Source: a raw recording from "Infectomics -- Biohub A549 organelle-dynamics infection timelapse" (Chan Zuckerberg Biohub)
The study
The archive films live A549 human lung adenocarcinoma cells carrying fluorescent reporters, in 3D over time on Mantis, a combined label-free and light-sheet microscope, with or without Zika or dengue virus. With this marker pair, nine fields of an uninfected well (C3) and nine of a dengue well (B4, MOI 5) are listed.

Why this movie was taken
It is one uninfected control field from well C3 (no virus or vehicle added), part of a systematic collection and not chosen for what it shows. Top: light-sheet fluorescence, green = H2B (nucleus), magenta = CAAX (plasma membrane). Bottom: label-free phase of the same field, one plane. No channel reports infection. 44 frames, 27.9 min apart, from 4.5 to 24.5 h after the other wells were infected (taking the archive's time as the first frame); 0.201 µm per pixel. Two frames empty in the archive appear black. Fluorescence is a projection that may not span the cells' whole depth, shown at fixed contrast with gamma 0.7; the brightest parts can saturate. Bleaching, drift and focus are uncorrected. Fields of one well can overlap, so they are not independent replicates.

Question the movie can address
How do the nuclei, membranes and overall appearance of uninfected cells behave over about 20 h, as a baseline for the infected well?

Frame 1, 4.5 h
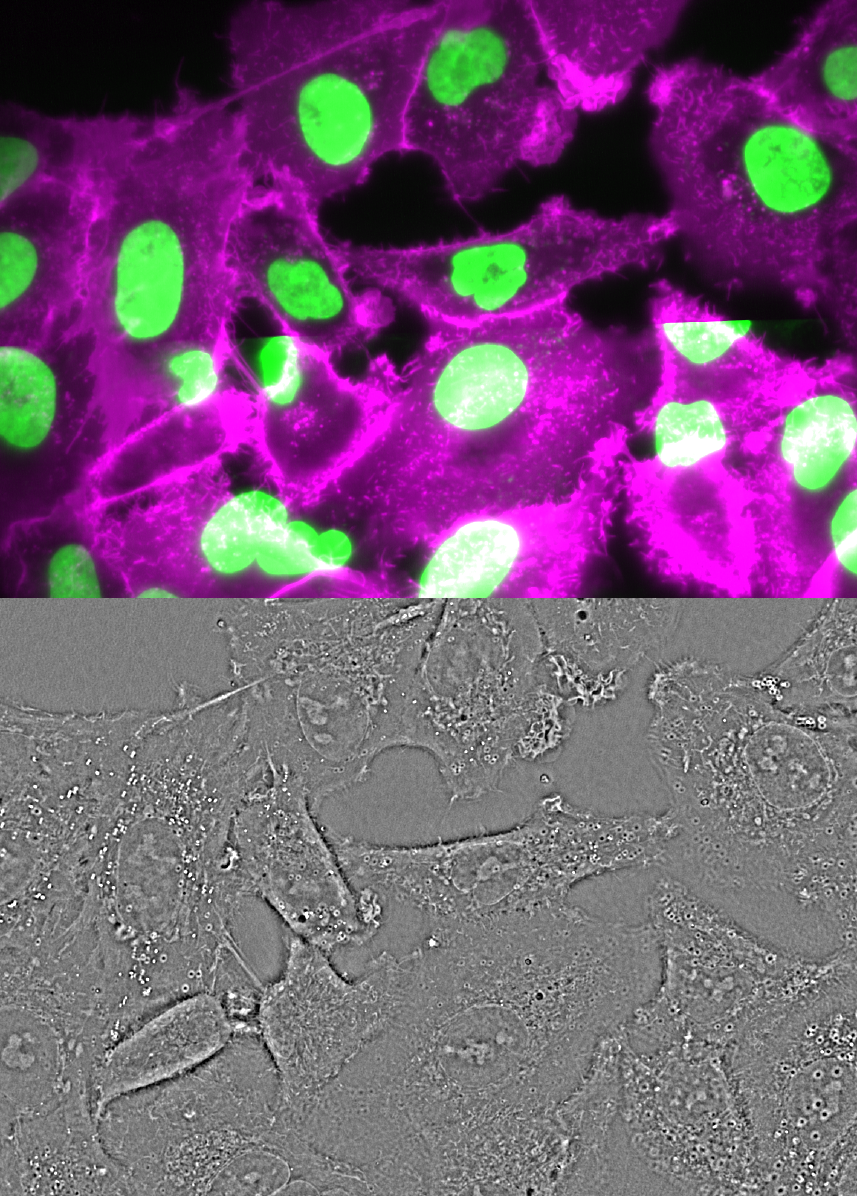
These are A549 cells, an adherent alveolar epithelial line that spreads, crawls, forms contacts and divides, typically about once a day in culture. H2B sits in nucleosomes and reports chromatin; CAAX, a lipid-anchoring motif, carries its reporter to the plasma membrane and some internal membranes. Phase adds nucleoli, vesicles and cell edges. Without virus, the next 20 h will show how much division, migration and death arise spontaneously, the baseline for judging dengue-exposed cells.

The cells form a subconfluent, broadly spread sheet with open substrate between them. The chromatin is decondensed and perforated by H2B-poor patches, some matching nucleoli in phase, so the visible nuclei are in interphase. Some nuclei are notched or lobed, showing that irregular nuclei occur without infection. The most lobed outline, near the lower edge, is probably two abutting nuclei, one of them notched: H2B saturates there, and a CAAX-labelled contact runs between two cells. CAAX marks spiky, ruffled margins and thin intercellular strands, suggesting active edges, while the many perinuclear granules are probably lipid droplets, endolysosomes or lamellar bodies. Two compact neighbours in the lower left, meeting at a narrow junction, may be recent daughters, but no division has been seen.

In the lower half, H2B is offset from the phase nuclei and abruptly brighter, so cut-off or displaced nuclei there are a registration effect, not damage.

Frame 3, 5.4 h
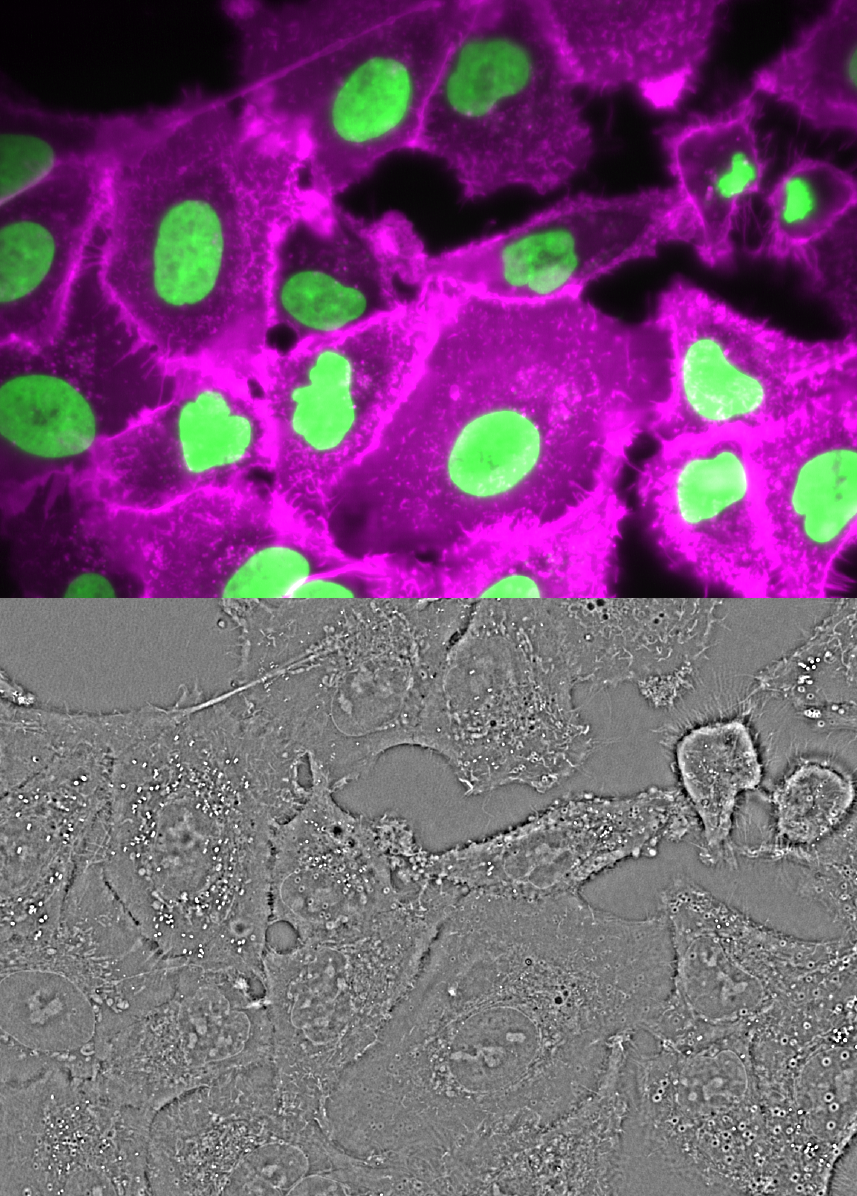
One cell has divided, the first division seen here. The broadly spread upper-right cell, whose nucleus was decondensed with visible nucleoli 56 min ago, is replaced by two small, phase-bright cells, each with a compact H2B mass and its own CAAX boundary. They are therefore in telophase with cytokinesis well advanced; rounding, metaphase and chromosome separation fell between these frames. The fine radiating fibres around them are probably retraction fibres, which in other adherent cells tether the rounded cell to its former footprint and guide respreading (PMC7614879). The substrate around them is newly exposed because the mother pulled in.

The compact lower-left pair has flattened, lost its dark phase edges and broadened its contacts, supporting the earlier guess that they are recent daughters. Their nuclei now align with phase and are genuinely lobed, perhaps from post-mitotic nuclear reassembly.

At the lower edge only the tops of the two abutting nuclei remain in view, so their shape cannot be followed for now.

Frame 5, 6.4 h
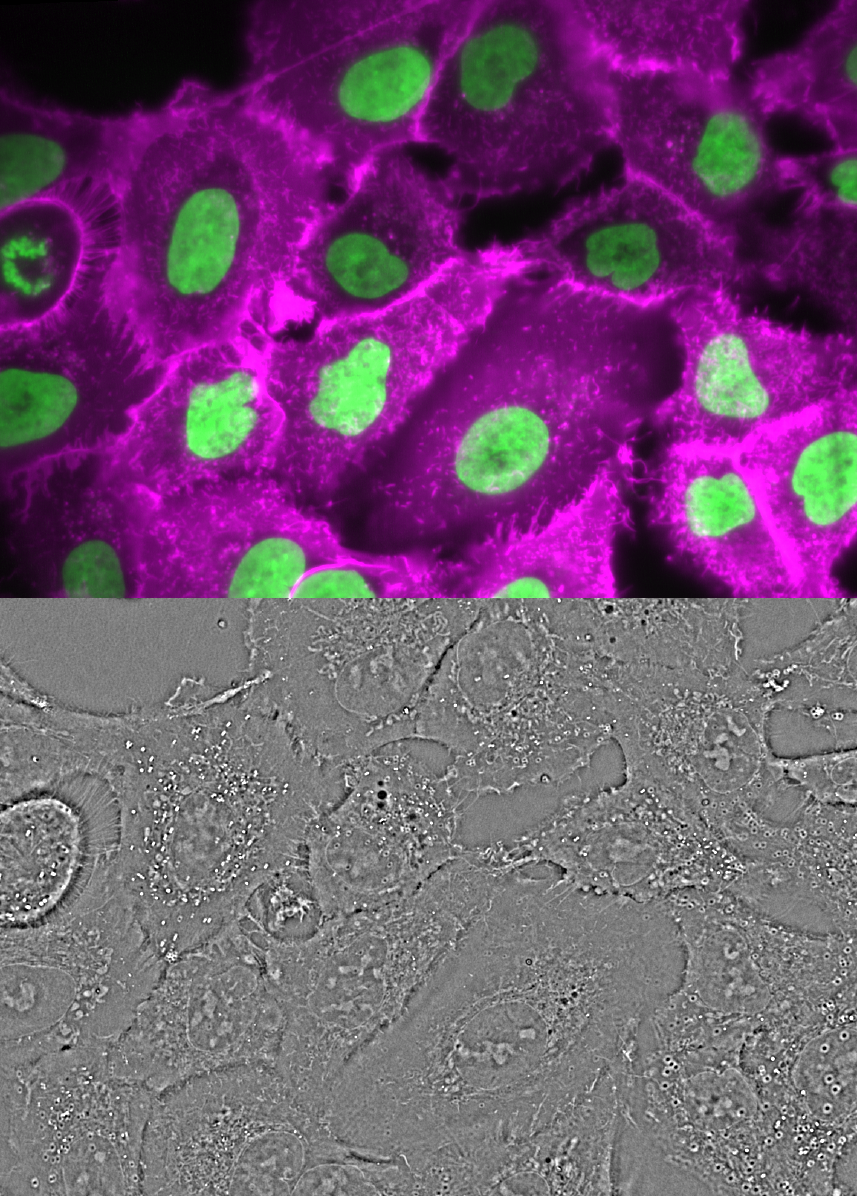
A second cell has entered mitosis while the first pair of daughters returns to interphase. In the cell at the left edge, the nucleus was still smooth and decondensed 28 min ago; H2B now marks separate chromosome masses in an open ring, and CAAX outlines a rounded cortex with radiating retraction fibres left in the old footprint. This is probably a prometaphase rosette, with chromosomes gathered around the forming spindle, though a metaphase plate seen end-on could look similar.

One upper-right daughter had already decondensed and flattened within the first 28 min, and now has a broad nucleus with nucleoli in phase and touches its neighbours, so rebuilding the nucleus and readhering are fast here. Its sister, cut by the edge, was still drawn in with dark phase margins at 5.9 h.

The spread cells are also closing gaps. The small cell left of centre broadens toward its upper neighbours, and the spindle-shaped cell shortens and widens, probably through lamellipodial spreading. The pocket beside the small cell first widened, at 5.9 h, and is now being filled by a CAAX-rich ruffle.

The lower nuclei's H2B drop, shared with CAAX, need not mean chromatin change; illumination or bleaching could explain it.

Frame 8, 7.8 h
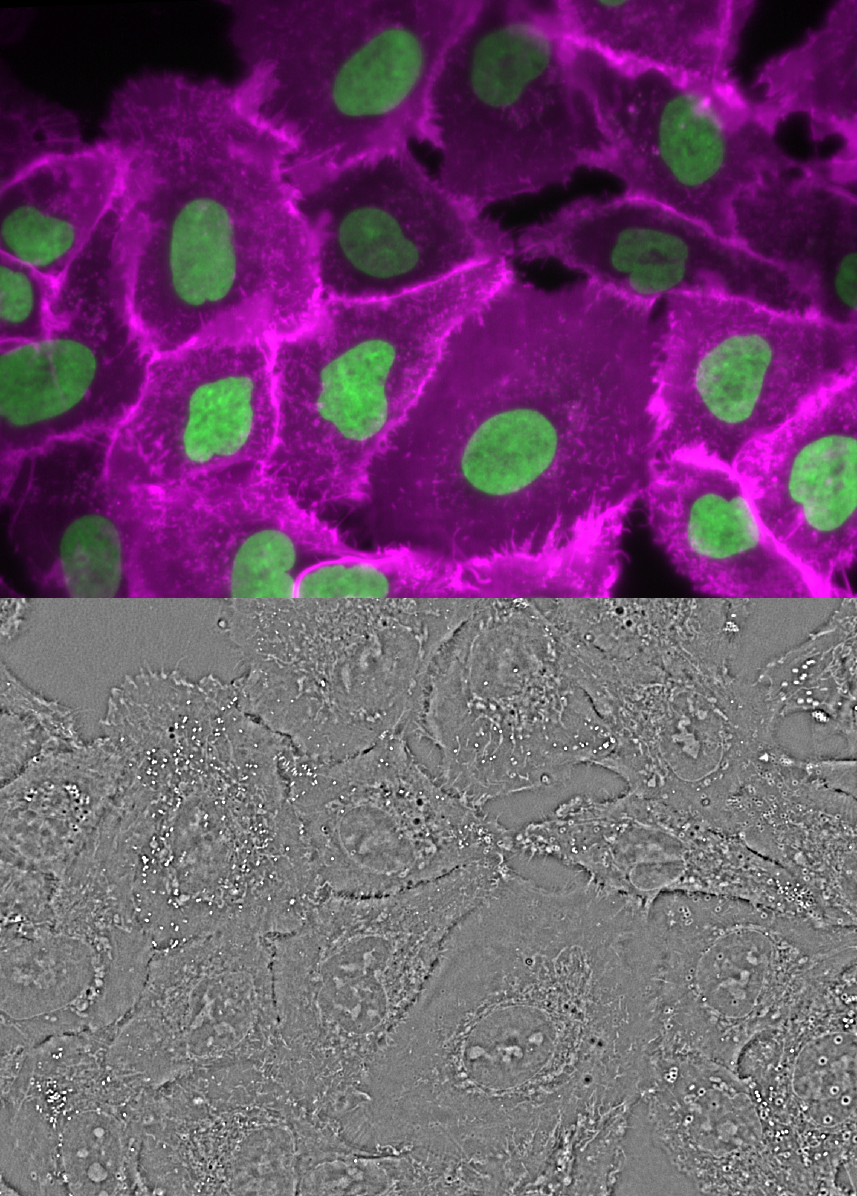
The second mitosis has succeeded, giving two daughters that are already back in interphase. The left-edge cell, caught with its chromosomes in a ring at 6.4 h, became two adjacent H2B nuclei separated by CAAX-labelled membrane within 56 min. Its spindle therefore separated the chromosomes and the cell cleaved in that window. By 7.8 h both nuclei look decondensed and the bright, rounded phase rim is gone, so the daughters have respread, probably as cortical tension fell and adhesions rebuilt. This matches the first pair's fast recovery.

Neighbours are also remodelling their edges. The tall cell beside the daughters pushes a spiky margin into the open substrate, while the cell to its upper left moves largely out of view. The right-hand neighbours press against the large central cell, narrowing the gap there, yet a small gap opens at its upper tip, so the earlier "closing gaps" was too general: contacts form and loosen.

Smoother H2B and more even CAAX in the central cell probably reflect imaging depth, since phase showed its thin lamella already present.

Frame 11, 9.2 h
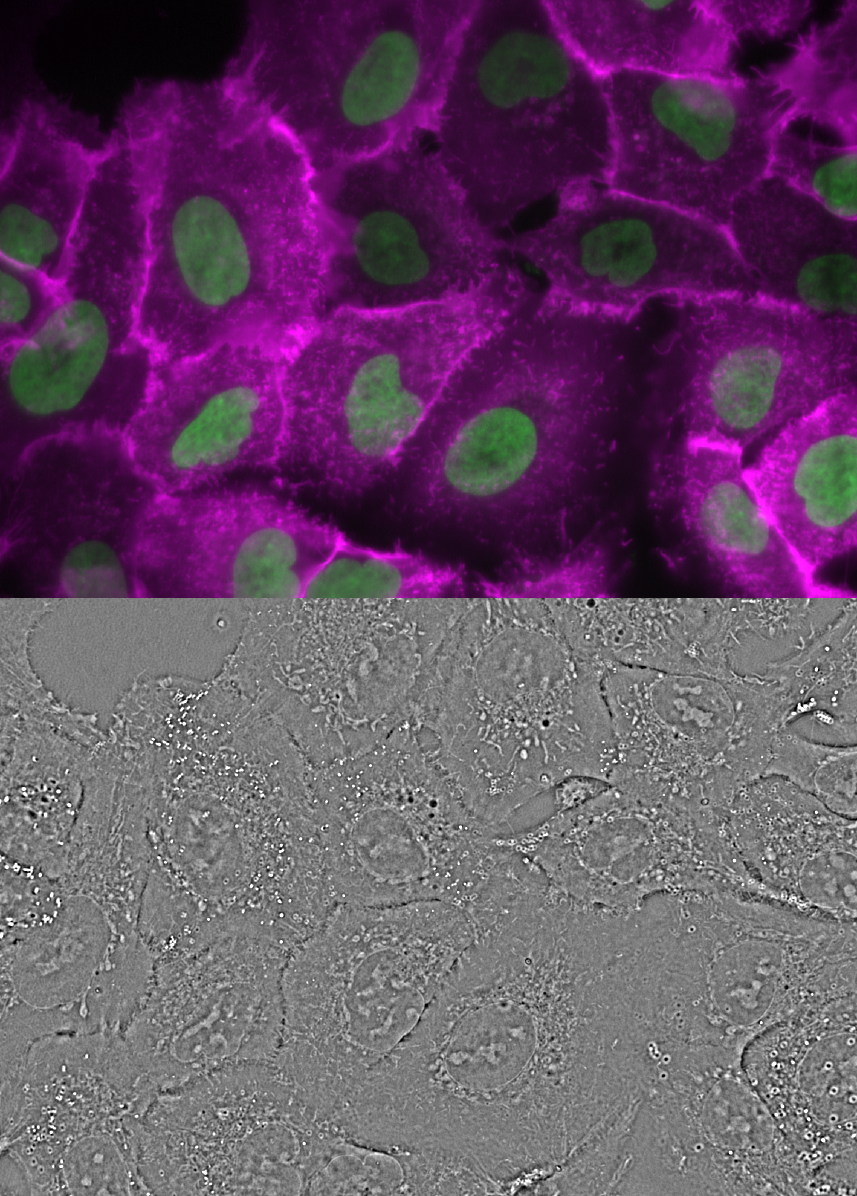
The sheet is consolidating by spreading and rearranging contacts, with no new mitosis visible. The spindle-shaped cell becomes shorter and broader, and the long gap above it, still open at 8.7 h, shrinks sharply by 9.2 h as a small ruffled, CAAX-positive protrusion appears at its right end. The gap at the large cell's upper tip also narrows, with membrane strands crossing it from 8.2 h. Actin-driven protrusion followed by adhesion probably does this. At the upper left, cells enclose the open substrate behind a concave margin, while the tall cell's granules shift toward that edge, perhaps reflecting front-rear polarity.

The large cell has not retracted: phase shows continuous thin lamella where CAAX fades, now reaching into the former lower-right gap. The dark bands more likely reflect imaging depth, as suggested earlier.

The neighbouring nucleus becomes more deeply notched without condensing, so this is interphase reshaping, possibly by cytoskeletal forces. A second nucleus appears at the right edge, probably by migration; division outside the view cannot be excluded.

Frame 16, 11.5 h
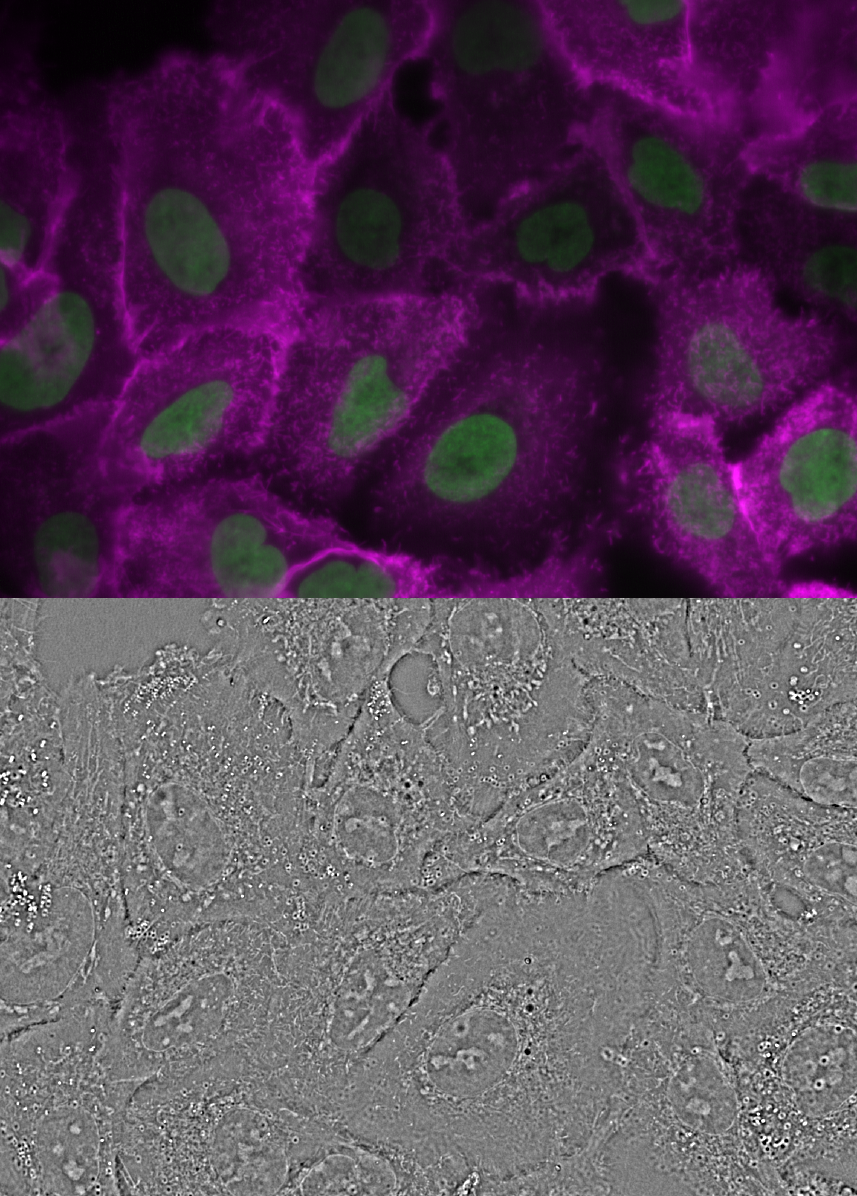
The sheet keeps reorganising without mitosis: the spindle-shaped cell draws in its right end as its upper-right neighbour moves down beside it. That neighbour's nucleus advances roughly 12–15 µm relative to nearby cells and becomes a tilted oval, while the spindle-shaped cell becomes compact and its already lobed nucleus shows a sharp lower notch. The tail's withdrawal leaves a small gap at its tip from 9.6 h, much reduced by 11.5 h. Actomyosin retraction coupled to the neighbour's spreading is a likely cause; which cell led is unclear.

Contacts open as well as close. The long gap above the spindle-shaped cell has sealed, but a tiny opening between the two upper cells widens from about 10.5 h into a smooth, rounded hole, perhaps because contractile margins pull apart.

The large cell's lamella now ends in a broad, curved front toward the right-hand cells in phase, where CAAX stays nearly dark, again favouring imaging depth over retraction. H2B dims across many interphase nuclei with CAAX, so bleaching or focus is likelier than chromatin loss. A displaced field at 10.1 h cuts some nuclei but brings the lower-edge pair fully into view: two separate interphase nuclei, each notched.

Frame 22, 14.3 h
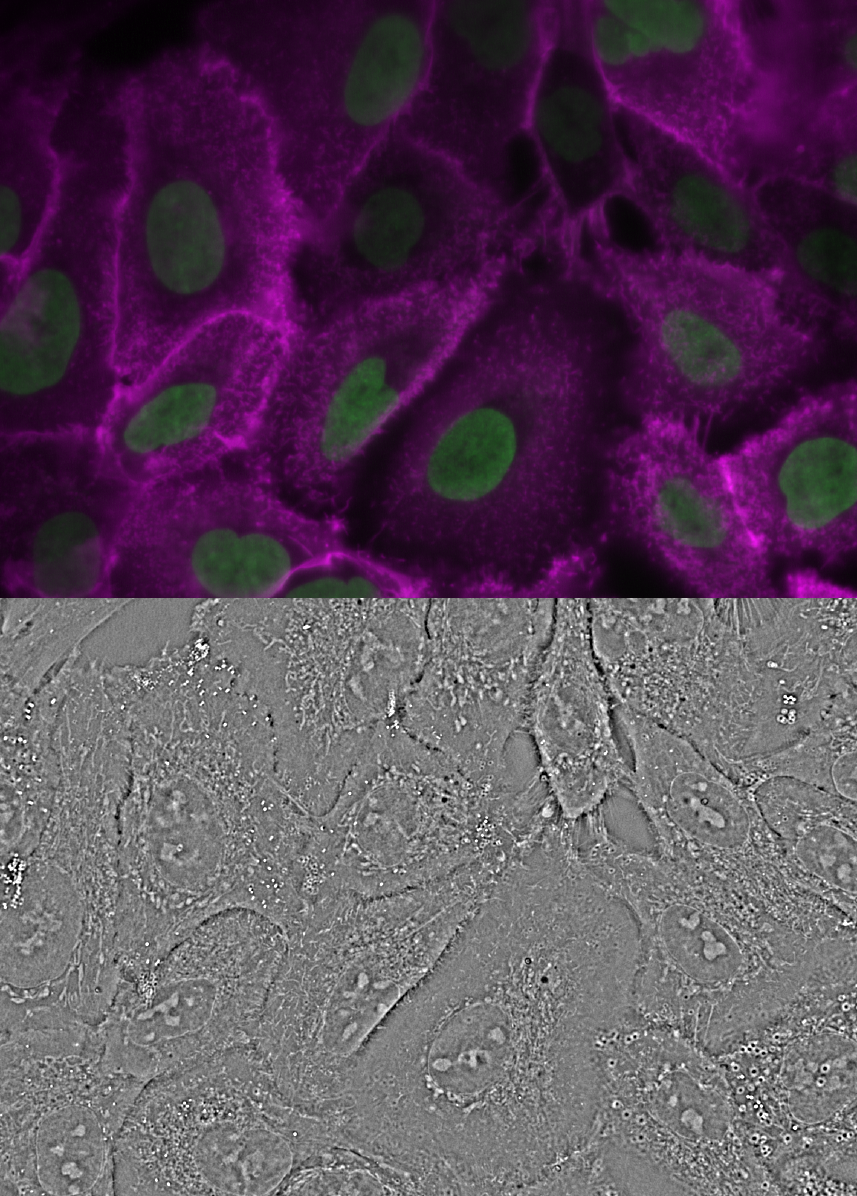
The spindle-shaped cell has turned and migrated out of its niche, squeezing between the upper neighbours. It first becomes triangular, with its apex pointing away from the large cell. Its nucleus then advances about 20 µm in all, mostly after 12.4 h, and lengthens along the direction of travel while keeping a shallow notch. Its H2B stays decondensed, so the narrower body and strong phase edges suggest a thicker, contracting migratory cell rather than mitotic rounding. Adhesions at its rear appear to release unevenly: gaps open on both sides of the tail from 13.3 h, while CAAX-positive strands, probably retraction fibres, still tether it at 14.3 h.

Neighbours respread as it leaves. The large cell's tip and the elongated cell beside it extend into part of the vacated ground, while the upper-right neighbour's nucleus shifts the opposite way. The rounded hole between the upper cells first lengthens along their contact, then closes in stages: most of it is covered by 12.9 h and a last pocket further along fills by about 13.8 h.

A cell moving in at the upper edge carries a multilobed interphase nucleus with a small rounded bud. No mitosis or death is evident; uninfected cells can thus change shape, detach and leave gaps through migration alone.

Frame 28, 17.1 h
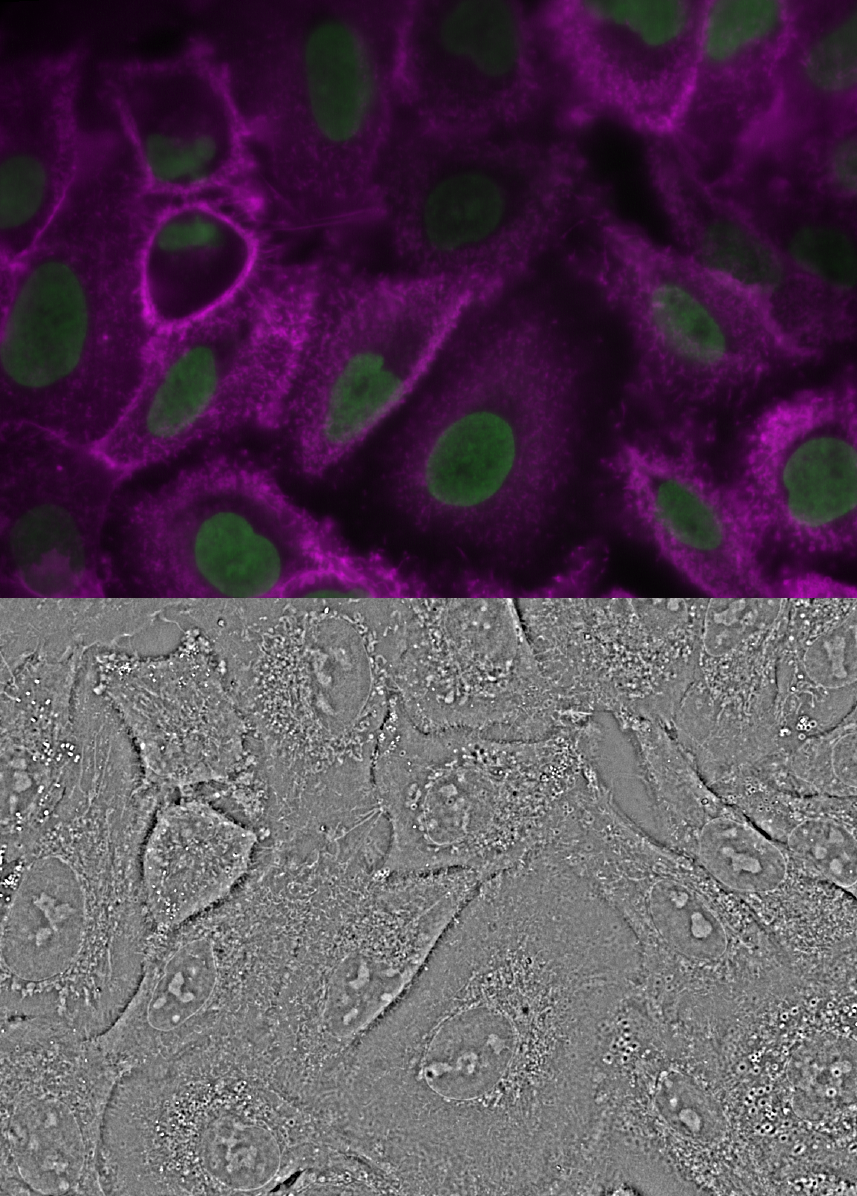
A third mitosis occurs in this field: the tall cell, spread and migrating for hours, divides. At 16.1 h its nucleus is rounder but still large, so it is in interphase or at most prophase. By 16.6 h it has rounded into a phase-bright sphere with H2B condensed into one irregular central clump, consistent with prometaphase or metaphase, and dense CAAX-positive retraction fibres mark its old footprint. By 17.1 h two daughters share a narrow junction, each with a small H2B mass facing its sister. Cytokinesis is therefore well advanced, and angular outlines in phase suggest respreading has begun. The hazy H2B probably reflects thick cells partly outside the imaged depth.

The spindle-shaped cell completes its exit. Its tail thins to a strand, then releases between 15.2 and 15.7 h as the body leaves view, supporting migration rather than mitotic rounding. The cell on the left extends over the vacated ground, probably by lamellipodial spreading, closing one gap while the other persists.

